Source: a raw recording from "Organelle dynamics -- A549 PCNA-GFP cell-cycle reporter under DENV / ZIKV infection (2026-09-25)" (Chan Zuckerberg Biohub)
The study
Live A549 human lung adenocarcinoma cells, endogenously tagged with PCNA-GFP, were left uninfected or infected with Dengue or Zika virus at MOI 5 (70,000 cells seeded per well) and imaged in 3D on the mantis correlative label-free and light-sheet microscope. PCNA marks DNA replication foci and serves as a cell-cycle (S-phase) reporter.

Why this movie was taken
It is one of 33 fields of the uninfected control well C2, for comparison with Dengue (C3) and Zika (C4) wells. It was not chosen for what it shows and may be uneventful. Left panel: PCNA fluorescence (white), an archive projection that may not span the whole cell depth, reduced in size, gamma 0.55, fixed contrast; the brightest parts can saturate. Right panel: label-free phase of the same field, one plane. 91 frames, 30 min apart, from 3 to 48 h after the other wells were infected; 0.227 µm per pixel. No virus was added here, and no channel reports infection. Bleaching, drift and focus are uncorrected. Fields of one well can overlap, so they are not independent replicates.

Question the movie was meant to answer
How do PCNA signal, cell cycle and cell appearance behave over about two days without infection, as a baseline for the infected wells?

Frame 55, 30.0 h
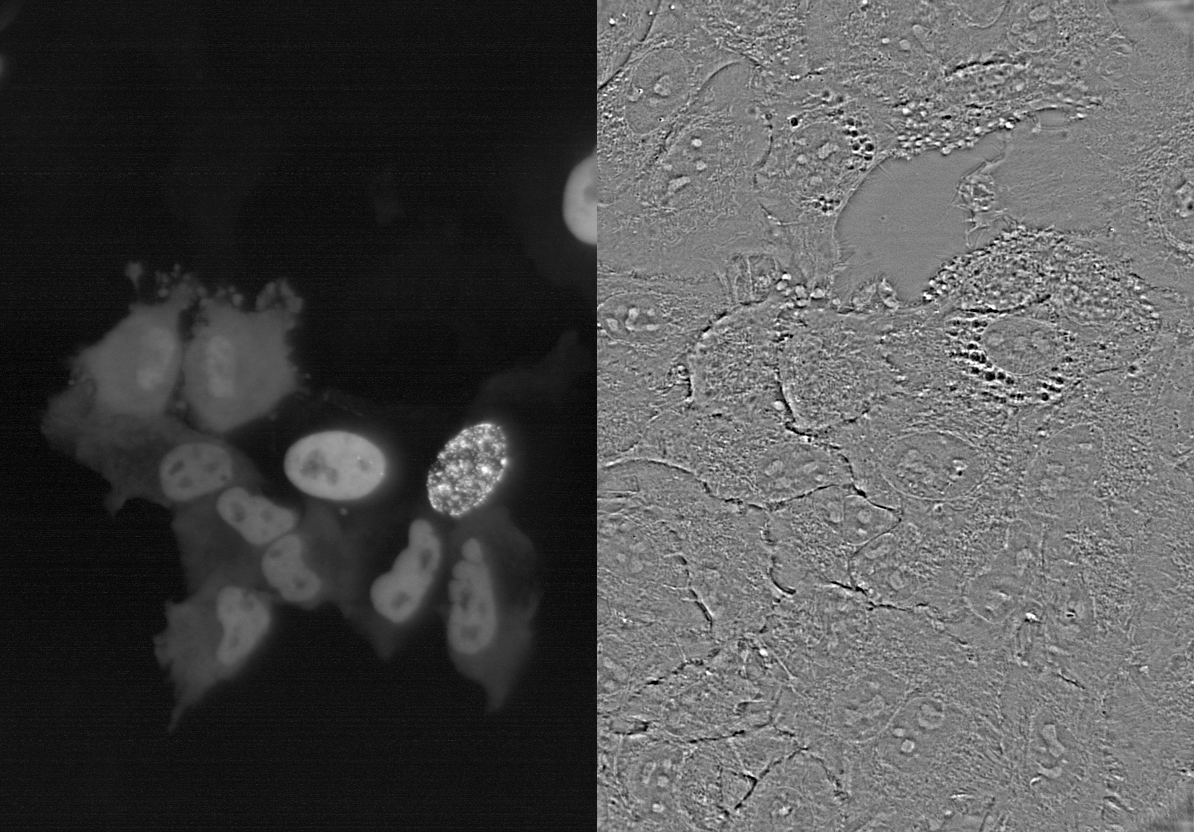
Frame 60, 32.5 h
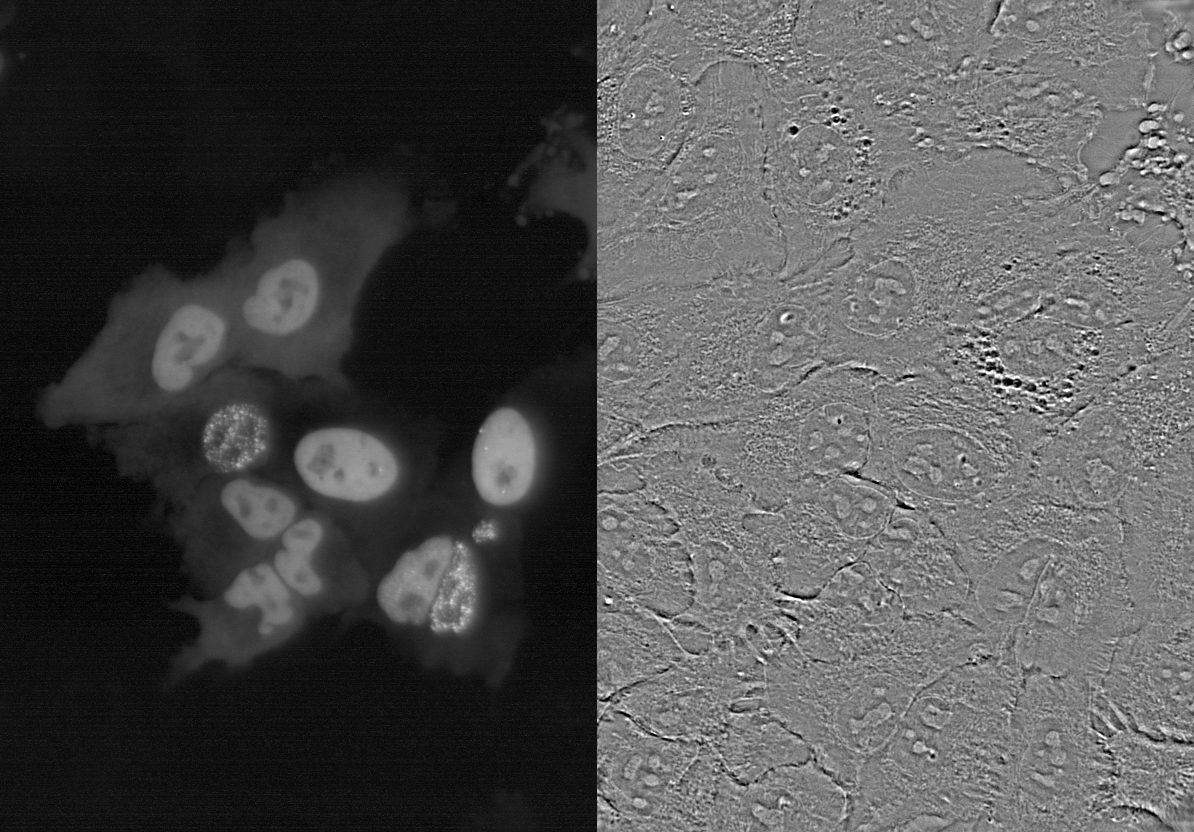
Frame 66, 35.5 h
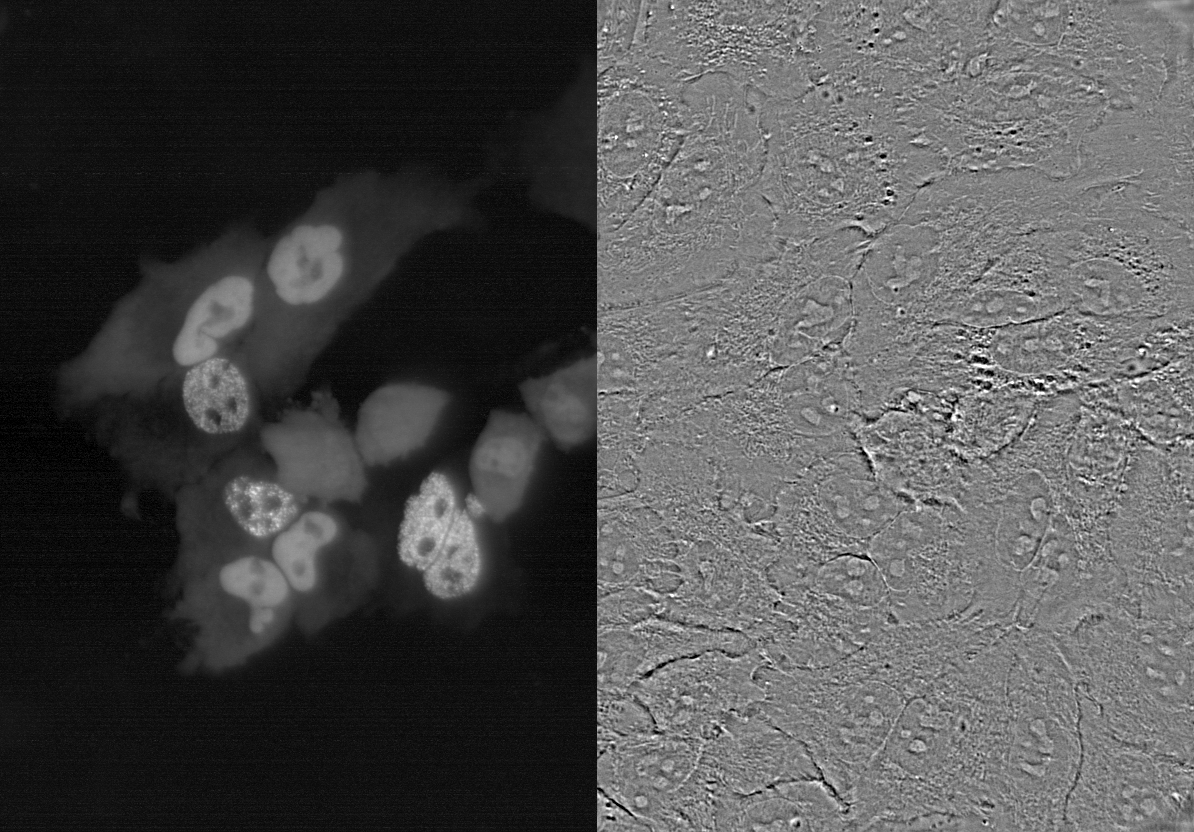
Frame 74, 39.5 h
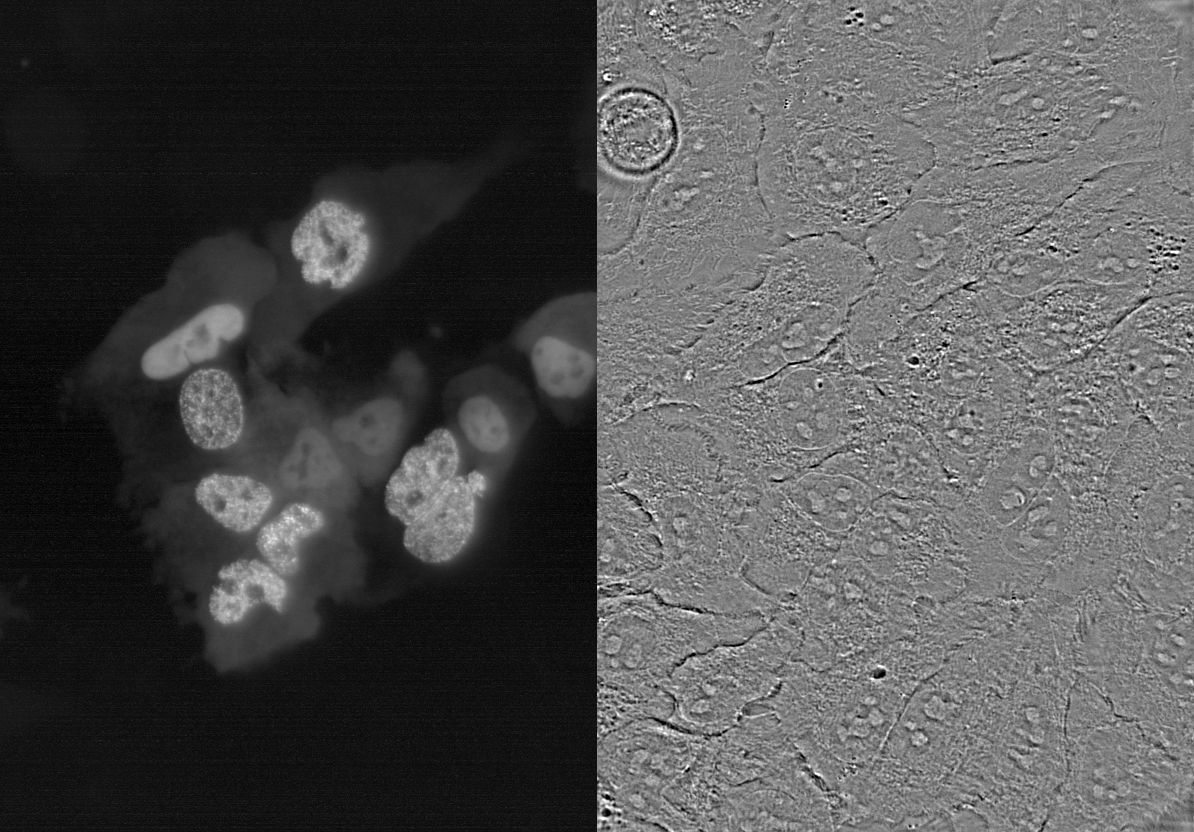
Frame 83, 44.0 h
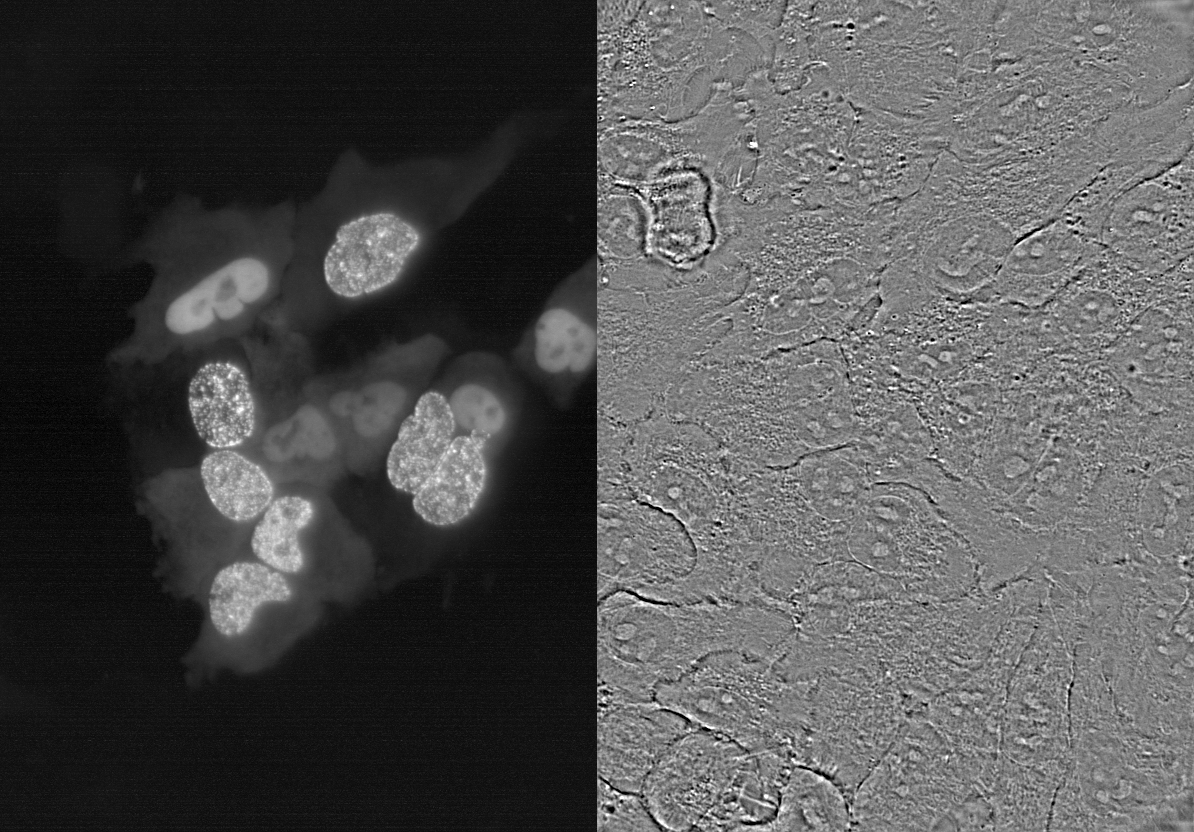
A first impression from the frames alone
A bud formed in interphase replicates on its parent's schedule and repeatedly approaches and leaves it. The nucleus is fairly smooth after mitosis, grows a protrusion around 28.5-30 h, and by 31-32.5 h has a body that looks detached. The body gains foci with its parent and later shows a rim and late spots. It lies apart at 32.5-33.5 h, against the nucleus at 36 h, apart at 37.5-39 h and close again from 39.5 h. Micronuclei that form after mitotic segregation errors are known often to replicate late or poorly. On-schedule replication with a fluctuating distance therefore suggests a live tether, or shared nucleoplasm for part of the time. The tether itself is inferred.

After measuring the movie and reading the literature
Leaky nucleus buds a fragment that replicates too
In one uninfected lung cancer cell, a daughter nucleus ballooned out a small bud about four hours after division, seemed to leak briefly, and the bud then moved micrometres away yet showed replication spots from the same half-hour frame as the main nucleus.

First, what is missing or went against the finding. There is one bud, and no envelope, DNA or 3D data, so rupture, content and tether cannot be tested here. The claimed second departure at 37.5-39 h fails. The bud's signal fades at 47-48 h while the parent's rises, so the schedules do not match to the end, or the bud leaves the projection. A signal ridge across the gap appears in only 4 of 8 frames.

What is seen. An uninfected A549 cell divides at 24.5-25 h. Its right daughter nucleus re-forms smooth, becomes lobed from 26.5 h, and at 29.0 h carries a bright balloon on a narrow neck. No separate body is visible before then, so the bud arose in interphase.

The first reader missed the next step. At 29.5 h the nucleus fell from 0.81 to 0.54 of its sister's PCNA level, the bud lost half of its own, and much of that cell's cytoplasm brightened, though one sampled spot hardly rose. Nuclear signal recovered, with a dip at 30.5 h, by 31.5 h. Transient envelope rupture and repair is the best reading but is inferred. Bleb first, rupture second is the reported order in mouse fibroblasts.

The bud moved to a half-maximum gap of 4.7 µm at 33.0 h and returned by 35.5 h, in projection.

Foci appear in bud and parent in the same frame (32.5 h); the sister follows one frame later. In 6 of 6 apparent sister pairs in this movie onsets differ, by about one to more than twenty frames. So bud and parent are matched more tightly than nuclei of equal age, but this is one event in 30-min bins, and two of the pairs come close. Bud edge brightness exceeds its centre at 41-43 h, then becomes noisy; a few late spots show at 46.5-47.5 h.

Does this show a live tether? No. Bud and nucleus share a cytoplasm and therefore the same S-phase signals (inference). A pointed end facing the parent, a neck until about 32.5 h and a tail at 34.5 h favour a link for part of the time.

The full sequence recurs in 0 of 5 other movies. Small bodies beside a nucleus occur in one control field, in a cell that never enters S phase there.

Interphase budding with occasional conversion to micronuclei is known in HeLa under hydroxyurea, as are stalked buds and bleb rupture, and micronuclei can replicate, often late. What is left is one continuous, drug-free record joining bleb, leak, separation and replication. The archive's 3D volumes could test the link.

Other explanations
1. Fully detached, import-competent micronucleus replicating through shared cytoplasm. For: gaps to 4.7 µm; no clear ridge in 4 of 8 frames. Against: neck at 58-60, tail at 64. About 40% for complete detachment at some time; it fits onset equally well.
2. Micronucleus or weak spot left from mitosis (lagging chromosome, bridge). For: 30-min sampling, lobed sisters, faint streaks at telophase. Against: no separate body in 46-52, neck at 53. About 8% for a body separate from birth.
3. Body from an overlapping cell. Against: neck, loss of signal with the parent, same onset frame. About 3%.
4. Illumination or focus dip at frame 54. For: a second cytoplasm spot hardly rose. Against: sister only 243 to 220, cytoplasm elsewhere in the cell nearly doubles, recovery over several frames. About 5%.
5. Projection overlap mimics the return. About 40% that true contact is not continuous after frame 66.
6. Bud finishing early, rupturing, or leaving the projection at frames 89-91. Unresolved.
7. Same-frame onset by chance: 1 event, 30-min bins; 1-2 sister pairs of 6 differ by as little as one frame. Cannot be excluded.

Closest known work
Nearest opened: PMC2851613 (passages read): time-lapse of HeLa H2B-GFP; 43% (147 of 344) of nuclear buds arose long after apparently normal mitosis by protrusion of the interphase nucleus, and a few appeared to become micronuclei. Same: interphase bud that may separate. Differs: hydroxyurea stress, no live replication marker in the passages read.
PMC3206950 (passages read): interphase budding coupled to cytoplasmic blebs, chromatin stalk, broken lamina. Same: stalked bud. Differs: cell system; no live replication timing of a bud in the passages read.
PMC13761373 (passages read): blebs typically form within 12 h of mitosis and mostly precede rupture. Same: bleb before leak, about 4 h after mitosis. Differs: NLS-GFP in mouse fibroblasts; no separated, replicating bleb in the passages read.
PMC5713313 and PMC6910827, passages read: micronuclei can replicate, often late or asynchronously; a both-replicating EdU class is scored. So on-time replication is not unprecedented. Differs: segregation errors, slippage or genotoxic treatment.
PMC12669966, PMC8657813: seen in search only, not opened.
Left as new: one continuous live record linking bleb, leak, separation and PCNA-scored replication, without drug.

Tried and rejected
Second separation at 37.5-39 h: merged at half-maximum. Continuous tether: ridge in only 4 of 8 frames. Straight-line gap profiles were dominated by haze. Automated nuclear integrals merged neighbours at frames 53, 56, 57 and were dropped. The radial rim measure is noisy after frame 81. Hand-placed ROIs were checked by overlay at 18 frames. Sister onsets were read by eye, pairs assigned by position. The phase plane did not resolve the bud.

Could projection or processing produce it? The gap, the return and the fading at frames 89-91 could be altered by a projection that omits part of the cell depth; the gap may be under- or overstated. Gamma was undone and the leak values are below saturation; late foci saturate, so late granularity is a lower-quality measure. No averaging was applied by the archive that is known to me. The same-frame onset and the leak are not easily made by projection, since the sister beside it behaves differently.

